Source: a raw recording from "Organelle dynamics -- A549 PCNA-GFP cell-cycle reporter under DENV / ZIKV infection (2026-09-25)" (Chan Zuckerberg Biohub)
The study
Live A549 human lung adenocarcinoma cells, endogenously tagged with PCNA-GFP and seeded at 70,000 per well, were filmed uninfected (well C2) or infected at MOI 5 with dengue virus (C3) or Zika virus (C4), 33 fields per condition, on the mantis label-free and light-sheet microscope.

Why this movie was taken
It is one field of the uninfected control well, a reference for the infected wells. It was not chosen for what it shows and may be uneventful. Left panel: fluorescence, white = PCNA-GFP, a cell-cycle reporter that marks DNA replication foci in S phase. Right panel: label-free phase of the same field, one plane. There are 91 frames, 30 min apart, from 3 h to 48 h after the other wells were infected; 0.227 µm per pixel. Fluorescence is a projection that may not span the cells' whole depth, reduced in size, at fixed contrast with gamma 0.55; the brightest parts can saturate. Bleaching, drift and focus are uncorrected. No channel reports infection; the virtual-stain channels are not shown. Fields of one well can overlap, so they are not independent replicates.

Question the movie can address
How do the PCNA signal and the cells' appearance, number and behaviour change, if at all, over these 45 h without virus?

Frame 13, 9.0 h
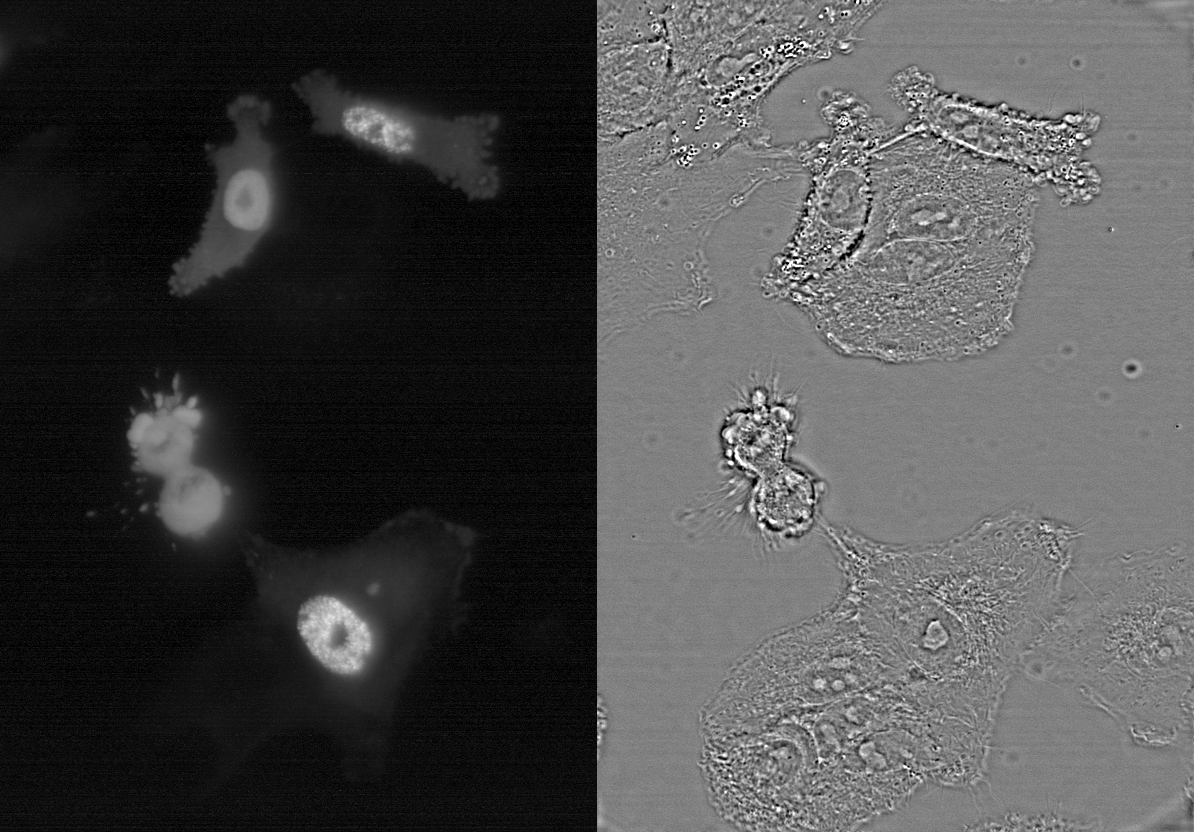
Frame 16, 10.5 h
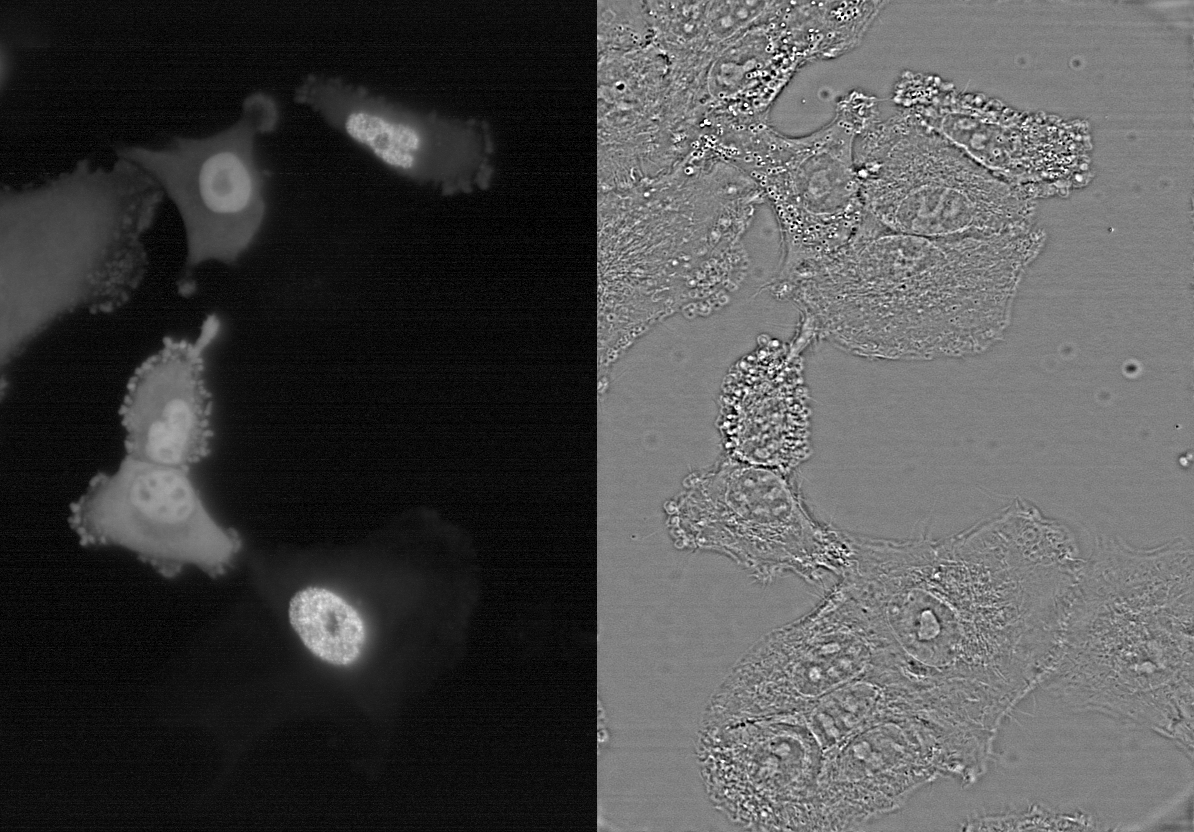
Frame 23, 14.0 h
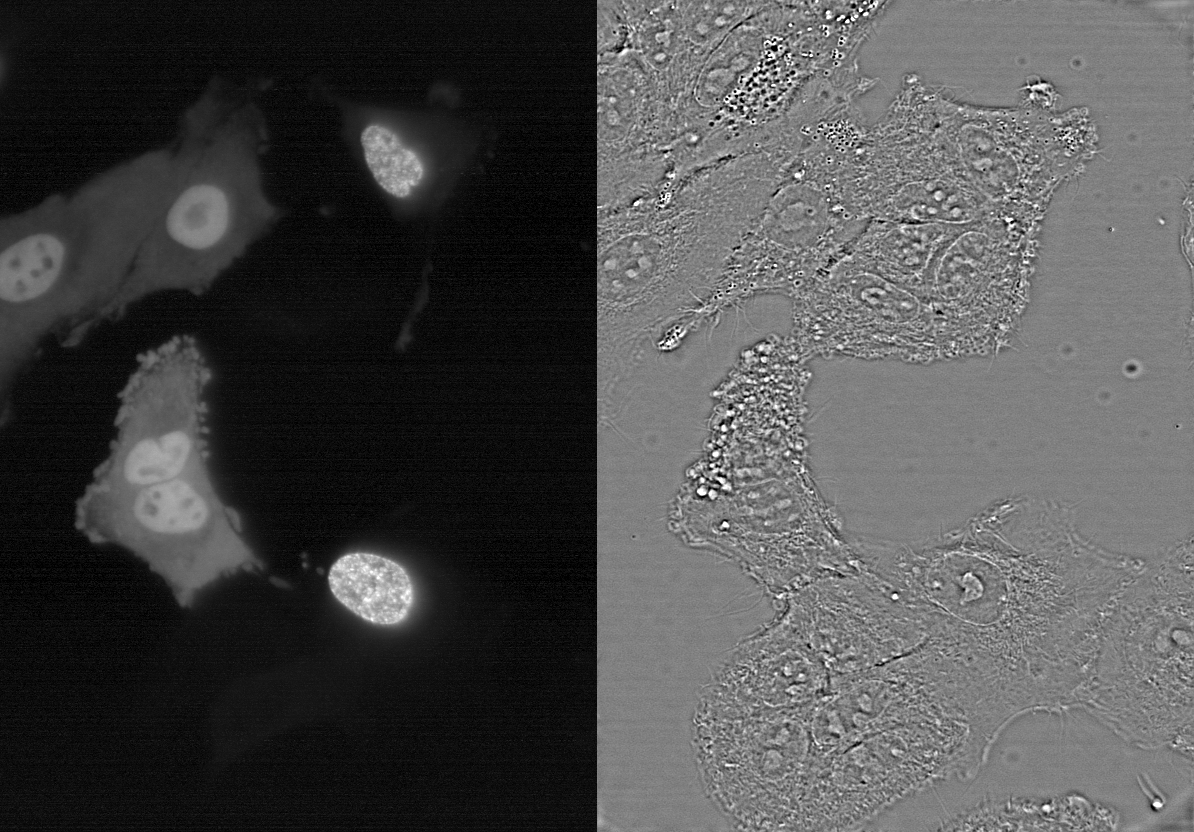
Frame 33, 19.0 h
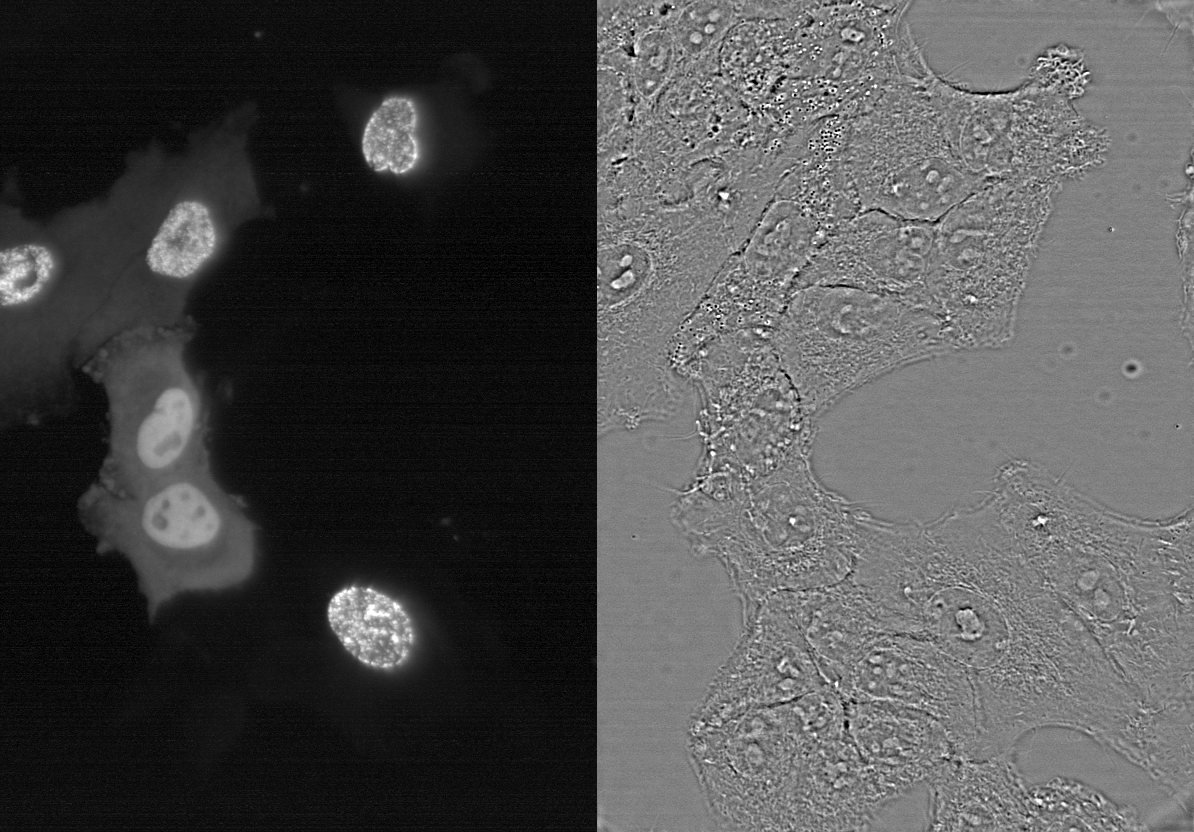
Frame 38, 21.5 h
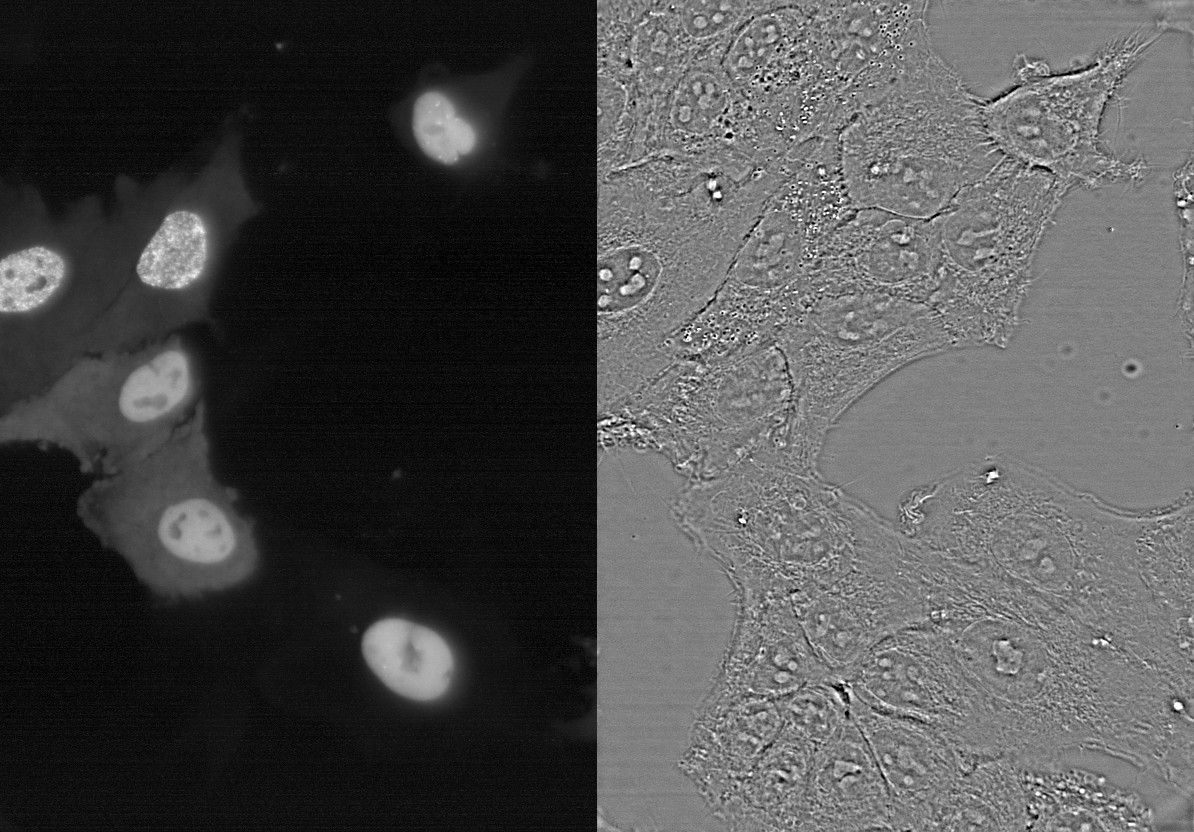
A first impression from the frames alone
Failure to re-enter S phase seems to follow reporter brightness. Frames: the daughters of the three brighter PCNA-GFP mothers show no foci for about 39, 21 and 17 h. The dimmest traceable mother, the elongated cell, has daughters that both replicate again. Cells with almost no reporter keep dividing through confluence in the same field. Inference: the arrest may reflect light dose absorbed by GFP or a burden from tagged PCNA, as well as natural quiescence. If so, this control carries a reporter-dependent arrest that could be mistaken for, or hide, a viral cell-cycle effect. There are only four pairs, and local density or clone differences could give the same pattern.

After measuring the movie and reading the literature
Reporter brightness alone does not explain daughter-cell pause
In this uninfected field, three pairs of daughter cells never start copying their DNA again, but in neighbouring fields daughters of similarly bright mothers do so within hours, so the glow alone does not explain the pause.

PCNA-GFP forms bright foci while a nucleus copies its DNA, so a daughter that stays smooth has not restarted S phase. The first reader saw daughters of three brighter mothers stay smooth while those of the dimmest replicated, and suggested that the reporter, or the light it absorbs, stops cells. The tests that would show this (light dose, unexposed wells, damage markers) cannot be run on these movies.

The observation is real. Daughters of the left cell show no foci for 39 h, of the lower cell for 21 h and of the small upper cell for 17.5 h: 6 of 6 nuclei. The elongated cell's two daughters enter S after 8.5 and 11.5 h. A focus index separates them, at most 0.09 against 0.25-0.27. Mother brightness ranks as stated, 2370, 2330 and 1808 against 1310 units, but there are four mothers.

The interpretation fails in the sister fields. The three brightest mothers there (2745, 2690, 2512) have 6 of 6 daughters begin replicating 4.5-9.5 h after birth and divide again. Overall 11 of 12 measured mothers there had a daughter re-enter; the exception was dim. In a test of 14 mothers, brightness predicts neither re-entry (P = 0.37) nor time to S (Spearman 0.07). The lower cell's daughters stay out although their nuclei (0.20-0.24) are dimmer than many that re-enter (up to 0.41).

Some measurements point the other way. The left cell has the highest G2 mean, and the left and small upper cells have the highest whole-cell signal at mitosis. The left daughter pair is the brightest measured (about 5500 against 4570 or less), and a cell-level comparison gives P = 0.045, though sisters are not independent and the mother-level value is 0.24. A weak effect at the extreme top is not excluded. Projection depth could shift these ranks, but could hardly hide foci for 17.5-39 h in frames that show them elsewhere.

What remains is variation between lineages, cause untested. The small upper cell's daughters carry a micronucleus and lobed nuclei, and the lower mother paused 6-7 h after S, the longest measured. Both could fit damage inherited from the mother, an established cause of arrest after mitosis (PMC5364389); the left mother shows neither. Confluence, judged by eye, may contribute late, but the left pair was born beside open space and bright sisters elsewhere replicate in a closed monolayer. Two pairs were followed for only 17.5-21 h, against a longest G1 of 14.5 h, so they may just be slow.

No paper comes with the record. The useful message is modest: one uninfected well contains lineages that stay out of S for 17.5-39 h, so arrest in infected wells needs many control lineages.

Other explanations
1. Reporter-dependent light damage or PCNA burden (first reader).
For: M1 and M3 lead on several whole-cell and nuclear totals, M1 on G2 mean; cell-level P = 0.045; 5 of 8 bright against 7 of 8 dimmer mothers re-enter.
Against: P1, Q1 and G exceed M1 in G2 total and 6 of 6 daughters re-enter and divide; dim M2 daughters, and one dim other2 daughter, do not re-enter; mother-level P = 0.24-0.37.
Likelihood as main cause 0.08; needs a light-dose or unexposed control, which cannot be run here.

2. Contact inhibition. Density was judged by eye, not measured.
For: M2 and M3 are born late, as the field fills.
Against: M1's daughters were born at 9 h beside open space; M4's replicate in the same field; P1's replicate inside a closed monolayer.
Likelihood as sole cause 0.1; as contributor 0.35.

3. Damage inherited from the mother or mitotic error. A sub-case of the best explanation, about 0.4 for M2 and M3; M1 shows neither sign.

4. Missed S phase or display artefact. A projection that does not span the cell could miss faint foci or misstate totals, above all in rounded mitotic cells, and reduction in size blurs small foci. But it would have to hide foci in six nuclei for 17.5-39 h, while the same frames show foci in M4's daughters and the lower-left edge cell. Likelihood 0.02 for non-re-entry; higher for errors in brightness rank.

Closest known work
PMC5364389 (opened; Barr 2017), the nearest. Same: unperturbed cells with endogenously tagged PCNA, of which a fraction (50 of 222 in one line) stop in G1 after mitosis; traced to mother S-phase damage through p53-p21; sisters usually behave alike. Differs: RPE1, red tag, p21 and 53BP1 measured; passages read do not relate arrest to reporter brightness. Left as new here: nothing beyond A549 examples without cause.

PMC5464964 (opened; Zerjatke 2017). Same: endogenous PCNA as an all-in-one cycle reporter, including quiescence. Differs: PCNA is lost on serum-starved exit; here M1's nuclei stay bright for 39 h with a partial decline (totals about 1640 to 945 and 1480 to 1100, bleaching uncorrected), and M3's do not decline.

PMC8718804 (opened). Blue light on GFP-expressing PC3 cells changes motility with intensity; names fluorophore concentration among modifiers of phototoxicity. Passages read do not test brightness against daughter fate.

PMC12738901, PMC10620154 (not opened, abstracts only). Light disturbs or delays mitosis; not reporter-dependent daughter arrest.

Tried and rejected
- Five brightness measures were compared (G2 total and mean, whole cell at mitosis, daughter pair, daughter nucleoplasm). They disagree on whether M1 and M3 exceed P1, Q1 and G; all are reported. Mitotic totals depend on rounding and projection depth, and boxes B and F were wrong. Daughter nuclear totals depend on mask area (M1 about 4400-4700 px, P1 about 2900).
- Tracks swap identity in crowding; births and most lineages were assigned by eye. F and H in other4 are least certain. Lineages were chosen for being traceable, which may favour some outcomes.
- P2's granddaughters in other3 show no S in about 12 h: too short to score.
- The 5-of-8 against 7-of-8 split was counted from a check and has no separate script.
- Long mother G2 as predictor: post hoc, and M1 breaks it.
- Dengue and Zika movies not opened.

